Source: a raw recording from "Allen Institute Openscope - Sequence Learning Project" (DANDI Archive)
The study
Head-fixed mice on a running wheel passively watch three 2 s greyscale natural movie clips (A, B, C) while a multi-plane two-photon microscope images four visual cortical areas at two depths each. Random-order sessions come before and after training sessions with the fixed sequence A-B-C. The collection was made to ask whether cortical neurons come to predict a learned sequence, and whether this is common to several areas.

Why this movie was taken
It is one training excerpt of many, not chosen for its content: repeats 143-153 of 500, 14 min in, after two earlier training sessions. Awake female mouse 688425 (148 days; Cux2-CreERT2;Camk2a-tTA;Ai93), posteromedial visual cortex (PM), 275 µm deep. GCaMP6f in upper-layer excitatory neurons brightens when a cell fires. Left: fluorescence. Right: same field as dF/F against each pixel's median in this clip, 0 to +37%, so steady brightness does not show. Clips run back to back, 2 s each: A onsets at 2.8 s and every 6 s after, B from 4.8 s, C from 0.8 s likewise. Recorded running speed is 0 throughout. 142 frames over 59.32 s, about 0.42 s apart, each averaging 4 raw frames; 1.21 µm per pixel. Motion-corrected by the authors, smoothed; no bleaching correction. Flickering speckle is noise. The authors' cell segmentation failed here.

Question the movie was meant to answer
Does fluorescence in this field change during the clips, where, and does any change relate to the timing of A, B or C?

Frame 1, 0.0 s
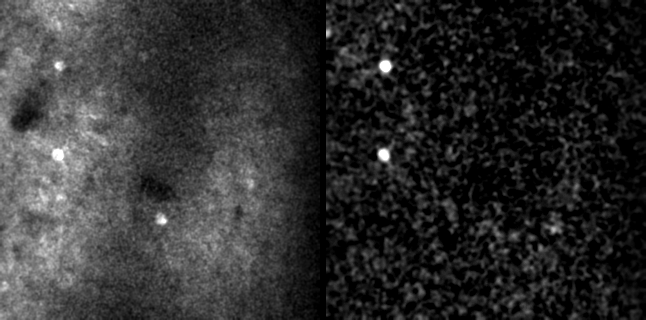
This is a patch of layer 2/3 in area PM, a higher visual area that receives much of its input from primary visual cortex. Its excitatory neurons signal through spikes. Each spike opens voltage-gated calcium channels, calcium binds GCaMP6f, and the cell brightens within a fraction of a second and then dims as calcium is pumped out, so fluorescence trails firing. In other recordings, upper-layer neurons fire sparsely, with few active at any moment. The experiment asks whether these cells follow particular clips, or come to anticipate them after repeated A-B-C exposure, while the animal sits still.

At this moment clip B is about 1.2 s in, and two soma-sized spots are well above their own medians, so two neurons have probably just fired bursts. A third, partial signal sits at the field's edge. Another bright cell, beside a dark gap in the tissue, barely appears in dF/F, so it is near its usual level: steady brightness may mean high indicator expression, high resting calcium or regular firing. The diffuse glow is mostly neuropil, the dense mesh of dendrites and axons. The dark gaps are probably blood vessels, and the broad dim band is probably the shadow of a vessel above. One frame cannot link the two active cells to B, since spontaneous firing would look the same.

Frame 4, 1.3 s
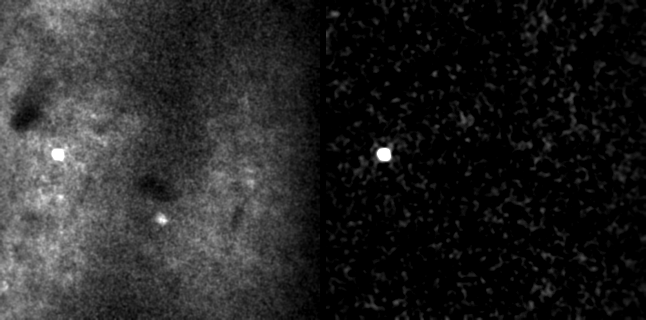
The two active neurons now part ways. The upper one has stopped firing: its GCaMP6f signal is clearly smaller by 0.4 s and close to baseline by 0.8 s, a fall fast enough to fit calcium being pumped out and released from the indicator after a burst. Because this decay began during B, the arrival of C at 0.8 s did not cause it.

The lower neuron stays bright, dips slightly around 0.8 s, then is brighter and fuller at 1.3 s. Without new spikes it should have dimmed as its neighbour did, so it has probably kept firing and then added a fresh burst near the B-to-C change. That could be a response to C, to late B, or spontaneous firing; one pass cannot separate them.

The neuropil's faint, widespread elevation also subsides after the first frame, perhaps reflecting less shared input, though slight focus drift could do the same. The steadily bright cell by the vessel does not change.

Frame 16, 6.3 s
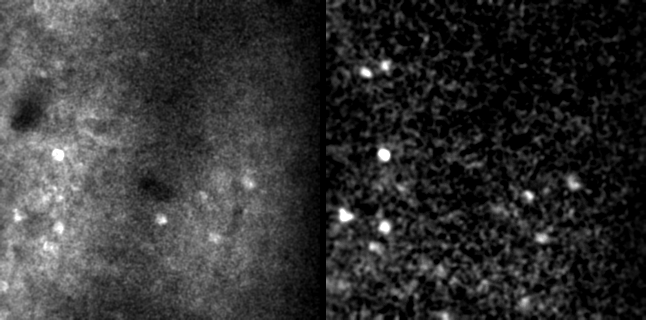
A group of PM neurons has now fired almost together. One far-side neuron and the neuropil are already rising at 5.9 s; by 6.3 s about fourteen scattered somata stand above baseline and neuropil is up roughly 2-6% on both sides of the dim band. Such joint onset suggests shared excitatory input, either visual drive from late B or a brief change in brain state. Focus drift is unlikely, because the steadily bright cell by the vessel stays put and hardly changes.

The long-active neuron stopped firing first: its GCaMP6f signal is about half down by 2.1 s, gone by 2.5 s and stays low through A. It fires again about 1.5 s into B together with the upper neuron, as both were doing at 0.0 s, 1.2 s into B. That weakens the idea that it responds mainly to C and makes late B a better candidate, though two passes could still coincide by chance.

Other cells fire sparsely between: one strongly late in C (2.5 s), one near the field's edge at 2.1 and 3.8 s, and one on the far side 0.6 s into A (3.4 s). A neuron bordering the dim band fires late in A, at 4.2 and 4.6 s, joined by a neighbour at 4.6 s; both are quiet by 5.5 s.

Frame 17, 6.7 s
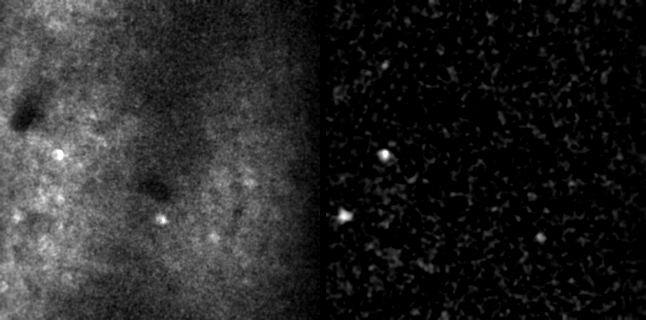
The shared burst was brief: most of the PM neurons that lit up at 6.3 s have stopped firing by 6.7 s, and the neuropil has fallen with them. A drop to near baseline within about 0.4 s fits GCaMP6f decay after only a few spikes, with calcium quickly cleared and no sustained drive behind it. The steadily bright cell by the vessel holds its place and level, which again argues against a focus shift as the main cause.

Two neurons on the more densely labelled side remain clearly above baseline, though dimmer, and a third across the field is faintly elevated. They probably fired larger bursts, or kept firing slightly longer, so their calcium takes more time to clear.

C does not begin until 6.8 s, so both the rise and the fall belong to late B and C's onset caused neither. A transient feature in B, anticipation of C or a short spontaneous event could each explain this; repetition at the same phase would help separate a clip-locked cause from a spontaneous one.

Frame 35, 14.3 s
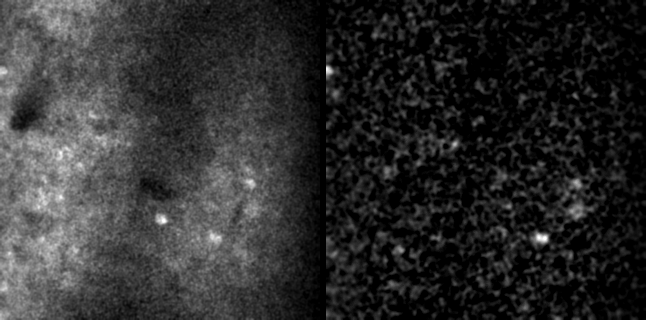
The field returns to sparse firing, but several of the cells taking turns are ones already seen. The lower neuron of the first frame does not stay silent after the shared burst: it brightens again at 7.2 s and strongly at 8.4 s, so it fires through most of C and is quiet only after A begins. That weakens a simple late-B preference.

About 0.5 s into A (9.3 s) one far-side neuron carries a very strong GCaMP6f transient, probably a burst of many spikes. It is the same neuron that fired 0.6 s into the previous A. The pair bordering the dim band also fires again, at 10.5 s, 1.7 s into A as before. Two passes each make these cells candidates for responses to particular moments of A, though chance remains possible.

Late in B, at 12.2 s, a few of the burst's cells are weakly raised again at the burst's phase, but most, including the lower neuron, are not. So the group event was not reproduced as a whole.

The far-side neuron faintly raised at 6.7 s grows through late C, peaks as A begins (8.8 s), falls silent, then fires strongly again at 14.3 s. It is active late in both C passes, which could mean a response to late C or anticipation of A.

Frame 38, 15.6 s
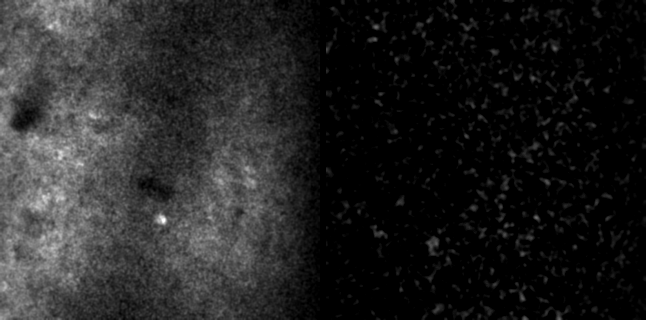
PM firing passes quickly from one small set of neurons to another, then almost stops early in A. The strong late-C neuron loses its GCaMP6f signal between 14.3 and 14.7 s, before A begins at 14.8 s. In the previous cycle its elevation lasted into early A, so its timing is not tightly repeated.

By 14.7 s, one neuron near the upper vessel gap and a small group on the densely labelled side have become active. Their rise also precedes A: it could follow late C, anticipate A or be spontaneous. The group is weaker at 15.1 s, when a different neuron lights up across the field, about 0.3 s into A. It is near baseline by 15.6 s, so it probably fired only briefly; one pass cannot make it an A response.

The diffuse neuropil elevation also fades stepwise, suggesting less shared input, although a slight focus change could contribute. A's onset brings no population-wide burst here.

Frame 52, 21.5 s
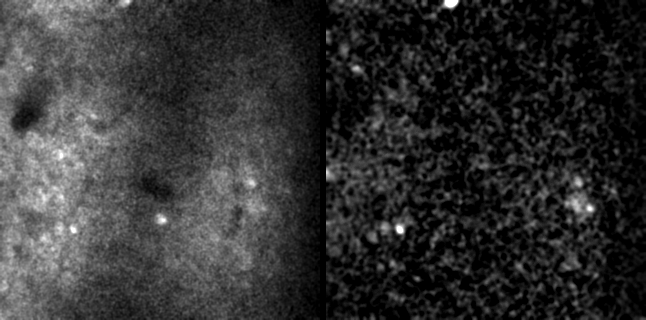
PM stays sparse through B and C, with small, changing sets of neurons firing, then becomes more broadly active early in the next A. Late in A (16.4 s) the neuron bordering the dim band gives only a weak signal, after strong ones in the two previous passes, so any late-A response varies in size or sometimes fails. Four neurons are up 0.9 s into B (17.7 s), the strongest beside the central vessel gap. By 18.5 s only one remains visibly raised. Different cells follow on the far side at 19.4 and 20.6 s, in early and late C.

By 21.5 s, GCaMP6f has risen strongly in a neuron at the field's edge, in one with dimmer neighbours on the densely labelled side, and in a far-side cluster, while the neuropil brightens by about 3-5%. The cluster includes the neuron that fired at this phase of A at 3.4 and 9.3 s. Shared input probably increased. The bright cell by the vessel holds its place, arguing against a large focus shift.

This is 0.7 s into A, yet the field was nearly silent at almost the same phase at 15.6 s, so A alone does not explain the broad rise; a state fluctuation despite stillness is plausible. Likewise, 18.5 s falls between the phases of the earlier burst and its decay but shows no group activity, weakening a reliable late-B response of the group.

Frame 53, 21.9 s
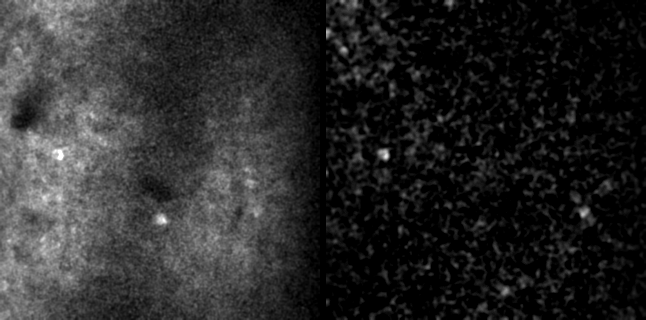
The wide activity early in A ends within one sample. The strong edge neuron and the burst-like neuron on the densely labelled side each fall to about a quarter of their peak, their dimmer neighbours drop to near baseline, and the neuropil fades over most of the field, though it stays patchily raised near the upper vessel gap. A fall of this size in 0.4 s fits GCaMP6f clearing after firing stops, since many other cells in this field dim as fast, and the fixed tissue structure stays unchanged, so a focus shift is not needed to explain it.

Meanwhile the neuron that fired at 0.0 s and from 6.3 to 8.4 s rises again 1.1 s into A, so it has probably just fired. It has now been active in A, B and C, which argues against tuning to one clip. One soma-sized signal persists in the far-side cluster, perhaps a neighbour of the cell that was brightest there.

A's image continues, so A's presence alone does not sustain the shared activity.

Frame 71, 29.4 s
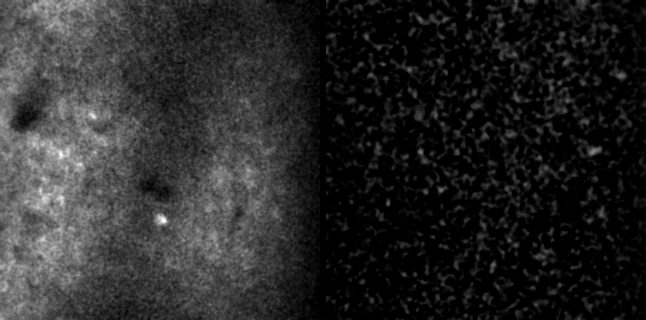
PM neurons keep handing activity from one small set to another, but two neighbours on the densely labelled side fire for longer than most. One was already up at 21.9 s; the other reaches a very strong peak at 22.3 s, late in A, and has fallen by more than half at 23.1 s. Both are active again at 24.4 s and in early C. GCaMP6f would largely decay between these samples, so each probably fired repeatedly across A, B and C, which argues against tuning to one brief moment.

The neuron bordering the dim band is different. It fires strongly at 22.3 s, 1.5 s into A, and is silent otherwise, its third strong response at this phase in four passes.

Late in C a far-side neuron rises from 25.7 s and stays bright into A at 26.9 s; it also fired late in C at 8.4 and 14.3 s. Two other neurons brighten strongly from 26.5 s. These rises precede A, so they follow late C or anticipate A. The far-side early-A neuron follows 0.5 s into A, as it did in three of the four earlier passes.

A strong neuron near the upper vessel gap fires at 28.2 s, while an edge neuron stays raised. The field is almost silent 0.6 s into B at 29.4 s. No group burst appears at 24.4 s, close to the first burst's phase.

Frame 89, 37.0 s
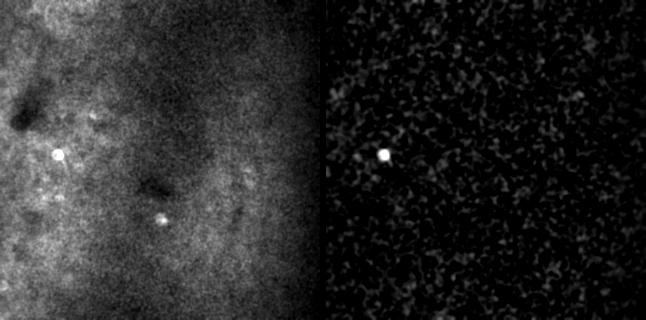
PM activity stays sparse until one neuron on the densely labelled side produces a very strong, lasting response. Only weak signals appear in late B and most of C. Then two neurons, one near the upper vessel gap and one on the far side, fire strongly at the C-to-A change (32.8 s). The first was also up at this change at 14.7 and 26.9 s, and the second late in C at 20.6 s. In late A (34.5 s) the neuron bordering the dim band fires strongly again beside a faint neuropil patch. It is the same cell, at the same phase, as at 4.2, 10.5 and 22.3 s, and it is silent between, so a response to a late part of A is now likely.

The dominant neuron is the one that was active at 0.0, 6.3 and 8.4 s. It begins to rise at the end of A, reaches the display ceiling by 34.9 s and stays there through B, dims at 36.6 s, then brightens again by 37.0 s. The dip and recovery show new spikes rather than slow clearance alone, although clipping hides the peaks. C, only 0.2 s old, did not start the episode. The upper neuron that was active with it at 0.0 and 6.3 s is raised again beside it from 34.9 to 36.2 s, so the two may share input.

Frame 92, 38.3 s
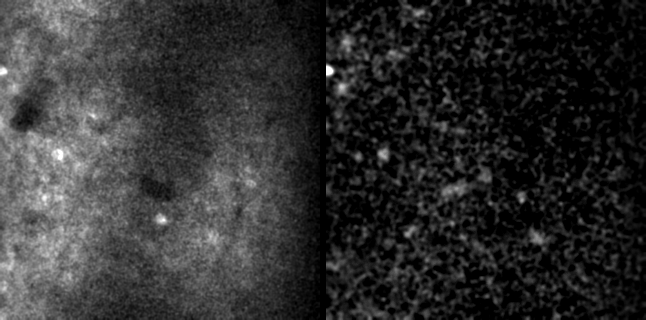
The dominant neuron's long firing episode winds down while other PM neurons take over briefly during C. Its GCaMP6f signal stays at the display ceiling at 37.4 s, drops steeply by 37.9 s, then changes little. Firing into early C followed by a pause would fit better than slow clearance alone, though clipping hides the peak. The response spans the B-to-C change, so neither clip alone bounds it. A smaller neighbour rises 0.6 s into C and then fades gradually, probably after a few spikes.

At 37.9 s a neuron beside the upper vessel gap fires strongly, with a thin streak leaving its soma. This is probably a proximal dendrite, where back-propagating spikes also open calcium channels. The soma has largely dimmed by 38.3 s, when a different neuron at the field's edge is strongly active, 0.5 s before A.

Faint patches near the central vessel gap probably reflect local neuropil activity. The staggered onsets argue against a single shared burst at C's onset, but do not exclude cells tuned to different moments of C.

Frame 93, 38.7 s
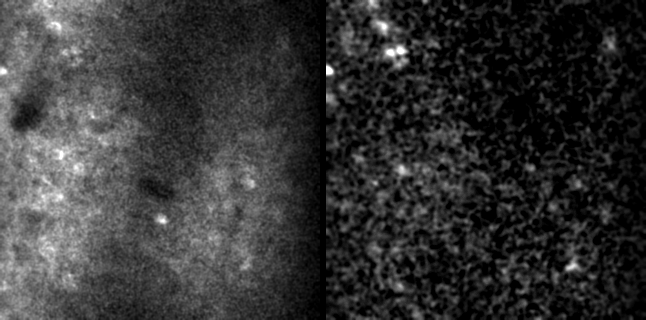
PM becomes broadly active at the very end of C. The neuropil, rising since 37.9 s, is now about 3-6% above baseline over most of the labelled tissue and many somata are raised, so shared input has probably increased, much as at 6.3 and 21.5 s. Most strikingly, two compact spots side by side beyond the upper vessel gap go from little signal to strongly raised within 0.4 s, with a dimmer spot beside them. They are probably neighbouring neurons that fired bursts together, though the bright rim of one large soma is possible. Another neuron nearby and one on the far side rise more modestly. The edge neuron stays at the display ceiling, so it has probably kept firing, although slow clearance of a large calcium load would look similar.

Several cells raised at 38.3 s fade meanwhile, so membership changes quickly even as the total grows.

A is still 0.1 s away, so this rise began in late C. Two of these cells have done it before: the edge neuron was up late in C at 14.3 and 26.5 s, and the far-side one late in C or as A began at 20.6 and 32.8 s. Some cells therefore do return near the C-to-A change, on some passes. A response to late C and anticipation of A would look alike here.

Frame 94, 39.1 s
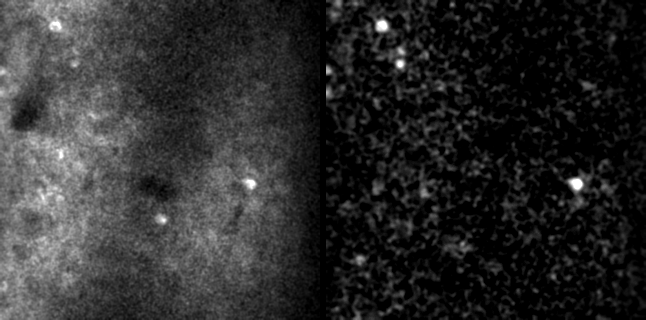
PM activity narrows to a few strongly active neurons as A begins. One far-side neuron, barely raised at 38.7 s, now has a very large GCaMP6f transient 0.3 s into A, so it has probably just fired a burst. It is the same neuron that fired 0.4-0.7 s into A at 3.4, 9.3, 21.5, 27.3 and, weakly, 33.2 s; only the A that began at 14.8 s left it quiet, when a different far-side cell fired. Visual latency and indicator rise both fit within the time since onset, so a response to A's opening is now the likeliest reading, although the slight rise at 38.7 s leaves room for some firing just before it.

The upper neuron near the edge was already modestly raised in late C and has now brightened sharply, so A did not start its activity, though it may have added spikes. Of the two adjacent spots, one disappears and the other fades, while the dimmer spot beside them strengthens. This favours separate sources over one large soma's rim.

The edge neuron and the neuropil fade, so the shared input of late C has weakened rather than been driven by A.

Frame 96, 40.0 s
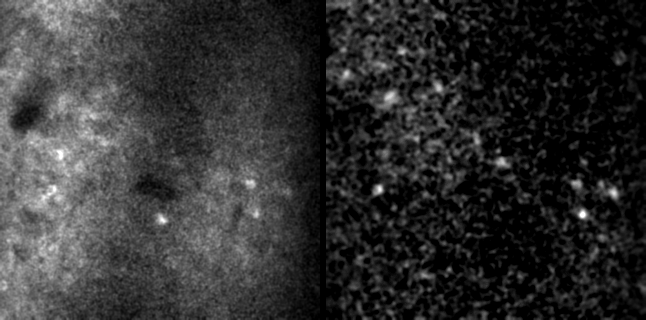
Activity in PM moves from a few strong bursts to weaker, more widespread activity as A continues. The far-side neuron stays at the display ceiling 0.7 s into A, then falls steeply by 1.2 s. It probably kept firing briefly before calcium cleared, and it has now fired early in six of seven complete A passes, which supports a response to A's opening. The upper neuron is nearly down by 1.2 s. Of the adjacent pair beneath it, one goes dark as its neighbour peaks, again favouring separate cells. Other neurons rise at 0.7 s, including one beside the dim band that is still faintly raised at 1.2 s.

By 1.2 s two other far-side neurons have become active, while neuropil rises to about 5% above baseline across the upper part of the densely labelled side and less on the far side, perhaps from shared synaptic input. Patchy elevation lingered near the upper vessel gap at 21.9 s, 1.1 s into A, so a clip-locked input deserves checking. Lateral position and fine tissue structure stay as usual, so focus drift is unlikely to be the main cause.

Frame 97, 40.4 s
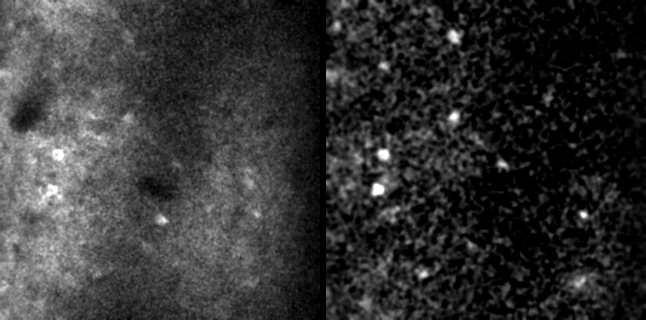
PM reaches one of its broadest activations of the movie: about sixteen somata are raised late in A, and neuropil stands about 5-6% above baseline across the densely labelled side and less on the far side. The elevation near the upper vessel gap persists and spreads downward, so shared input has lasted for several samples and has not faded. A state fluctuation could produce this as well as A.

Within it two neighbouring neurons fire strongly. The lower one was already raised at 40.0 s and brightens further, so it has probably added spikes. The upper one, the dominant neuron of the previous B, goes from weak signal to a very large GCaMP6f transient within 0.4 s. Its soma shows a bright rim around a darker centre, as expected when the indicator fills cytoplasm but not the nucleus, which supports a real somatic signal. The upper neuron that was active with it at 0.0, 6.3 and 34.9 s is weakly up again.

Of two more active neurons near the dim band, one is the late-A cell. It fires 1.6 s into A, after strong responses at 1.4-1.8 s into A at 4.2, 10.5, 22.3 and 34.5 s. The wide activation does not repeat at this phase; the field was quiet at 16.4 s.

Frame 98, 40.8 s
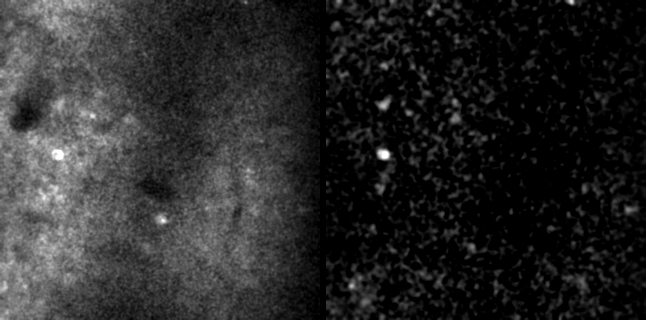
The broad firing that closed A ends within one sample and narrows to one strongly active PM neuron, while neuropil falls from about 5% above baseline to near it. The upper of the two neighbours keeps its GCaMP6f signal at the display ceiling and its soma still looks bright, so it probably fired more spikes, although slow clearance of a large calcium load would look similar. The lower neighbour falls to about a third of its peak within 0.4 s. The two cells therefore shared only a brief overlap, not one sustained drive.

The late-A neuron near the dim band also fades, by roughly half, as in earlier passes once A ends, and a weaker soma rises above the pair. Another cell lights up at the field's edge, only partly in view.

These falls are within the range GCaMP6f shows elsewhere in this field after firing stops. The steadily bright cell by the vessel also dims by about 8%, close to its usual fluctuation, so a slight focus change cannot be excluded but need not explain them. B is only starting, too recently to have caused these changes; the surviving neuron's response began in A.

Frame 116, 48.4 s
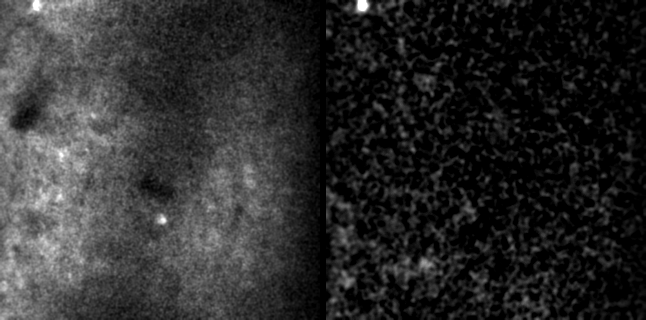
PM passes through a deep lull, then fires sparsely through C and A, nearly falls silent, and ends with one cell firing strongly late in B. The neuron that began in A stays at the display ceiling for about 0.9 s of B, is much dimmer by 42.1 s, and brightens again 0.5 s into C (43.3 s), probably through new spikes. Its activity spans three clips, arguing against tuning to one. Neuropil sinks about 4% below its usual level from 42.1 to 42.9 s, the lowest of the movie so far, and recovers at 43.3 s, as if shared input fell away after the broad activation and then returned.

The far-side late-C neuron is up from 44.2 s and remains raised 1.1 s into A, as it did around the A that began at 26.8 s. Its stronger far-side neighbour, the early-A neuron, then gives one of its largest responses 0.6 s into A (45.4 s). The late-A neuron follows weakly at 46.3 s, 1.5 s into A. All three keep their earlier phases.

An edge neuron, faintly raised 0.3 s into B, reaches the display ceiling by 48.4 s, suggesting a burst of spikes, with faint neuropil patches low on the densely labelled side. This is within 0.1 s of the first group burst's phase, yet no such burst occurs, so that event was probably not a reliable late-B response.

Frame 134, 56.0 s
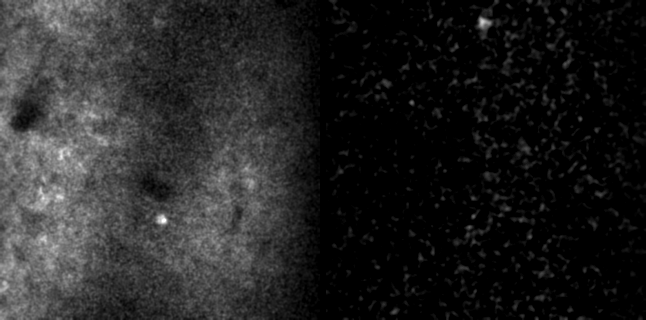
PM returns to brief, sparse firing and ends this interval almost quiet. The edge neuron's burst is over by 49.6 s, 0.8 s into C, when only weak signals remain. At 50.9 s two widely separated neurons, one beyond the upper vessel gap and one on the far side, carry strong GCaMP6f transients. A is only 0.1 s old and the far-side one is already faintly raised at 50.5 s, so its spikes probably began in late C. It is the same cell that was up around the C-to-A change at 20.6, 32.8 and 38.7 s, about four passes in ten. A response to late C and anticipation of A cannot be told apart here.

In A, the far-side early-A neuron rises more weakly at 51.3 s, an upper neuron fires strongly at 52.2 s, and the neuron bordering the dim band fires strongly at 52.6 s, 1.8 s into A. This last cell has now responded strongly or weakly late in almost every A and nowhere else, so a tie to a late part of A is convincing.

At 53.4 s, 0.6 s into B, the field is nearly silent, as it was at this phase at 29.4 s. One modest soma follows late in B, another in mid-C. By 56.0 s neuropil on the densely labelled side falls about 3% below its usual level, perhaps from reduced shared input.

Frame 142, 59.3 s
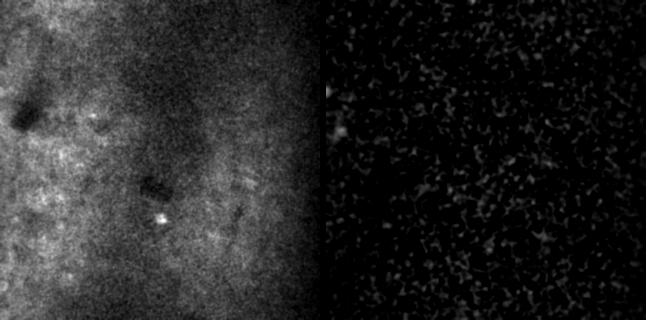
PM ends the excerpt as it spent most of it, with brief firing in a few neurons, then near silence. The far-side late-C neuron fires 1.6 s into C (56.4 s), its usual phase, is lost by 0.4 s into A, then returns much stronger 1.3 s into A (58.1 s). It probably fired two separate bursts, so its preference for late C is partial. Between them the early-A neuron is weakly raised at 57.2 s, 0.4 s into A, with weaker somata and a faint neuropil rise that fade. The late-A neuron stays quiet in this pass, while its neighbour is faintly up at 58.5 s. The late-C neuron's second burst is almost gone by 58.9 s.

At 59.3 s, 0.5 s into B, only weak signals near one edge remain, as at this phase at 29.4 and 53.4 s. Few cells are active in the first second of most B passes, so B's onset drives little firing here.

Across the movie most neurons fire irregularly, but a few keep a clip phase. One bordering the dim band fires 1.4-1.8 s into A in seven of ten passes and at no other phase. One on the far side fires early in nine of ten. The late-C neuron does so in about seven of ten. Repetition supports visual responses to moments of A; anticipation is not shown.

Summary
Layer 2/3 excitatory neurons in PM integrate visual and cortical input. When they spike, calcium enters and GCaMP6f brightens, then dims as calcium is cleared. Here firing was sparse and handed quickly between small sets of cells, with most signals lasting under a second. About fourteen somata and the neuropil rose together at 6.3 s and had mostly fallen by 6.7 s. Other broad rises came at 21.5 s and from about 38.3 to 40.4 s; neuropil then sank to its lowest level at 42.5 s. One neuron dominated from 34.9 to 37.4 s and again from 40.4 to 41.7 s. Against this irregular background a few cells returned at the same clip phase. The field was nearly silent at 15.6, 29.4, 53.4 and 59.3 s. Silence means little detectable firing: in this mouse line, wide-field imaging detects only about 16% of single spikes and 24% of spike pairs (PMC8060029). The image stayed laterally fixed and showed no clear focus change at the main events.

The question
Yes, for a few cells. Fluorescence changes in scattered somata on both sides of the dim band and, more weakly, in neuropil. A neuron bordering the dim band fires 1.4-1.8 s into A in seven of ten passes (4.2, 10.5, 22.3, 34.5, 40.4, 46.3, 52.6 s) and never clearly at another phase. A far-side neuron rises within about 0.7 s of A's onset in nine of ten, with two exceptions to its timing (5.9-6.3 and 14.3 s). Another far-side neuron is active late in C in about seven of ten, sometimes into A, but also fires at 6.3 and 58.1 s. Firing is low in the first second of most B passes. The broad events do not keep a phase, nor does the dominant neuron. In mice watching a repeated film, recorded electrically, most AM-PM neurons favour particular moments (PMC10619982). Late-C firing could be a response to C or anticipation of A; nothing here separates them, and most cells show no detectable tie.

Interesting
1. The late-A neuron seems to follow A's content rather than the 6 s rhythm. At the matched place in a random-order recording of this mouse, its four largest signals all fell late in A, whatever clip came before. It was silent in an earlier A-B-C excerpt, so the response may come and go. The timing here is secure; the match between days is fairly secure. Test: average it over all 500 repeats and every random-order A.

2. The dominant neuron and a neuron above it on the densely labelled side fire together. The upper one was clearly active only while the dominant one was (0.0, 6.3, 34.9-36.2, 40.0-40.4 s). They may share input or be connected. Moderate confidence, from four episodes. Test: correlate them across whole sessions, then record both electrically or stimulate one.

3. Broad events came while the wheel was still (6.3, 21.5, 38.3-40.4 s). Arousal fluctuations are a plausible guess. Test: compare pupil size, face movement and the other planes.

